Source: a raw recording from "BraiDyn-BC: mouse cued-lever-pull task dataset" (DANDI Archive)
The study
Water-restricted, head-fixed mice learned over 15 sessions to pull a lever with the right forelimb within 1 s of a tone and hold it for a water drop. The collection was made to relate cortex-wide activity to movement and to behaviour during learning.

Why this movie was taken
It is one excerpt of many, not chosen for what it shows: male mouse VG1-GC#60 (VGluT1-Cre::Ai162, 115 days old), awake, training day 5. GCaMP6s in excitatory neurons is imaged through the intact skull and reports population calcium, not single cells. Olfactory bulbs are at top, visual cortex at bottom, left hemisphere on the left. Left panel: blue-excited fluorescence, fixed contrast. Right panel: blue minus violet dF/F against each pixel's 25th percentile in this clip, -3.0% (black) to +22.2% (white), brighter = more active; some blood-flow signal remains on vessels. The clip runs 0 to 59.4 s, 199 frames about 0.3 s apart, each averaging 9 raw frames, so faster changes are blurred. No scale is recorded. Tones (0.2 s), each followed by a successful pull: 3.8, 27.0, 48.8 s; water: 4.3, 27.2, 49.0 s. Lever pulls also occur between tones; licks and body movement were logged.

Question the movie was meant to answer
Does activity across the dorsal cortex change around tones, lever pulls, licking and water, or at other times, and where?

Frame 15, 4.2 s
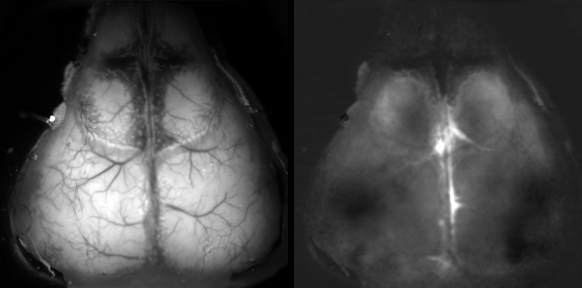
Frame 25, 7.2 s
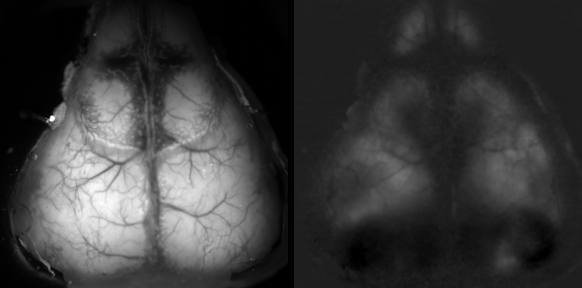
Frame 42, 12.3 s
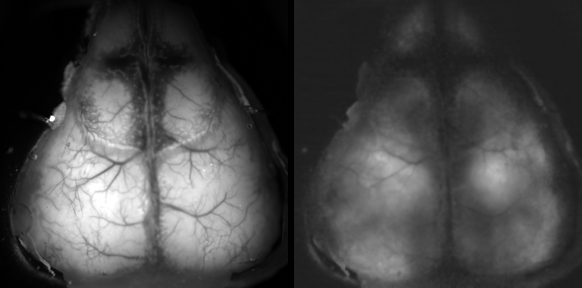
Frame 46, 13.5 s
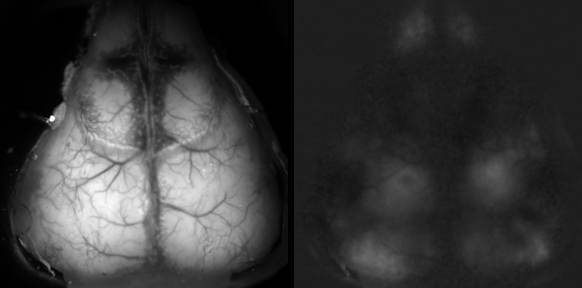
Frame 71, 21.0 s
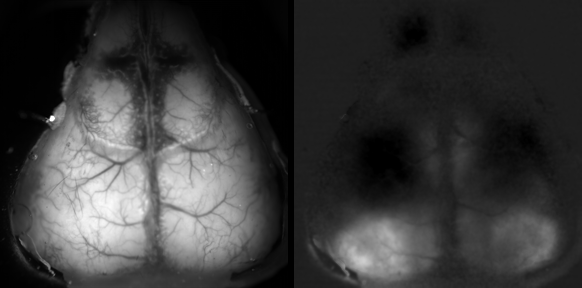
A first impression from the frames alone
Sinus and vein mouths light up as an effort signal with its own time course. Seen: the sinus borders and tributary mouths brighten within one frame at 4.2, 27.3 and 48.9-49.2 s, and again at 11.7 and 59.4 s without reward. The signal stays sharp along vessel walls and fades while somatosensory cortex stays bright (6.6, 30.3, 52.5 s). The notes record that it more than halves at 49.5 s during a held pull and then recovers. Known: swelling with blood should darken a vessel, and intracranial pressure can rise with movement. Inference: bracing or breath-holding compresses the sinus or presses the brain toward the skull, so a widefield movie may carry an unplanned readout of effort. The same artefact could be mistaken for medial motor or retrosplenial firing.

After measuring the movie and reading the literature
Midline brain veins lighten during lever pulls
When these mice pull and lick, the big vein along the brain's midline and the veins entering it brighten at once and fade within about a second of release, most likely because blood briefly leaves them and not because nearby neurons fire; what drives this was not measured.

What decides the cause is missing: there were no direct violet frames, GFP mouse, pressure, breathing, muscle or axial-position records. What follows is a confirmed vascular signal with an inferred mechanism.

Seen: the edges of the superior sagittal sinus and the mouths of its veins brighten within one or two 0.3 s frames at each rewarded pull. Raw blue fluorescence rises about 27-37% over the vessel mask and up to about 55% at the right mouth. Smaller events occur without reward at 11.7 and 59.4 s. At 49.5 s it collapses from 30 to 8% and recovers while somatosensory cortex stays bright. It fades within two to four frames of release, though slow GCaMP6s decay exaggerates the contrast with cortex.

It recurs in 6/6 movies from four mice. Across 84 pull bouts, excess above 3% appears in 36/39 with licking and 13/45 without; in the one rest movie it appears in 6/6 unlicked bouts of at least 0.5 s. So licking is a strong companion in the task but not a requirement.

It is not image sliding: shifts are at most 0.08 pixel, though they correlate with the events. It is unlikely to be mainly cortical firing. The pattern is vessel-shaped, and the violet signal, reconstructed from the two panels, rises in 6/6 movies and in 49/49 clear bouts even with conservative damping. One crude damping guess gave the opposite sign in one movie. Dark veins lightening in both colours means less blood there. Whether they are compressed, actively constricted or pressed against the skull is untested.

'Effort' is largely not supported. Longer pulls give bigger peaks in 4/6 movies, in 3/6 when only the first 1.2 s counts, and in 1/5 once licking is held constant. Persistence through long holds is seen in 13/18, but in 0/3 in one mouse. Body load predicts the sinus less well than it predicts somatosensory cortex.

The searched passages of the source paper do not discuss it. The nearest opened work, Eyre and colleagues, reports an early haemoglobin fall in veins draining into the sagittal sinus at locomotion onset and suggests pressure compression. New here is the behaviour, the whole-midline view through intact skull and the simultaneous calcium imaging.

Processing shapes the display: 1:1 subtraction leaves 9-22% at the sinus because blue changes at least twice as much as violet, while regression, as the authors use for ROI signals, removes nearly all of it, a partly circular test. Subtraction, averaging and excerpting cannot create the raw-blue lightening. Simple-subtraction maps risk mistaking it for medial cortical activity.

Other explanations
1. Lateral motion or registration: shifts of 0.08 px or less cannot make about 50% changes and both borders rise, although shift correlates in time. About 4% as main source.
2. Axial motion pressing brain to skull and thinning the midline blood layer: would lighten both channels; not separable from compression here. About 25%.
3. Active venous or dural constriction: about 20%. Fast release argues mildly against it. Not tested.
4. Medial motor or retrosplenial calcium as main source: vessel-shaped and in reconstructed violet, so about 5%. Some neighbouring calcium is certainly mixed in: displayed signal 10-20 px away is still 2-7% at peaks.
5. Licking or jaw movement rather than pulling or effort: 36/39 licked vs 13/45 unlicked bouts makes this a serious contributor in task movies. It is not required: 6/6 rest bouts of 0.5 s or more show the signal with no lick detected. Undetected jaw movement is not excluded.
6. Processing. 1:1 subtraction creates the displayed residue (9-22%) because blue changes 2.0-2.8 times violet; regression leaves -1.4 to +2.1%, partly circular. It cannot create the raw-blue lightening. Averaging 9 frames blurs latency and could hide a lead or lag, but cannot create the signal. The 25th-percentile baseline sets scale only. Choosing this excerpt could bias how often it occurs, not whether it does.

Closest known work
Nearest opened: PMC11931294 (Eyre 2025; abstract, Discussion and passages read). Same: awake head-fixed mice, early fast haemoglobin fall in large veins draining to the sagittal sinus and in meningeal veins at movement onset; ICP compression offered as one cause. Differs: locomotion, thinned window, spectroscopy without neural imaging (they ask for GCaMP). They found no dependence on movement size (p=0.98); my duration result does not clearly contradict this after controlling for licks.
Left as new: the same kind of event with forelimb pulling and licking, across the whole dorsal midline through intact skull, beside calcium, and persisting in 13/18 long holds.
PMC4181491 (Gao & Drew abstract, opened): most dural vessels constrict in locomotion, -11.2%. Differs: two-photon, single vessels.
PMC12119086 (opened in passages): GFP shows haemodynamic occlusion at locomotion onset; the sinus is suspected in ACC; licking and chewing move the brain. Differs: no sinus map.
PMC4764666 (Gao & Drew 2016): not openable; known via Eyre for dural constriction and ICP rise.
PMC6893036: seen only in search.

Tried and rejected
- Rigid, regional and left-right registration and a shift/gain/offset model: rejected as cause.
- Sharpness/focus: up to 3%, not sufficient; axial motion remains open.
- First motion script failed, rerun as a check.
- Crude damping guess with opposite sign in rec_16131018: replaced and stress-tested.
- Grading by pull length: withdrawn as a general claim after first-1.2-s and lick-controlled tests.
- Body load as the driver: rec_16131018 load peaks at 14-16 s while the sinus peaks at 13.2 s with licks.
- My earlier wording that it leads the cortical blood response: seen as a later SSp violet dip in the main movie, not tested across movies.
- Not runnable: breathing, pressure, EMG, lever force, GFP, direct violet.

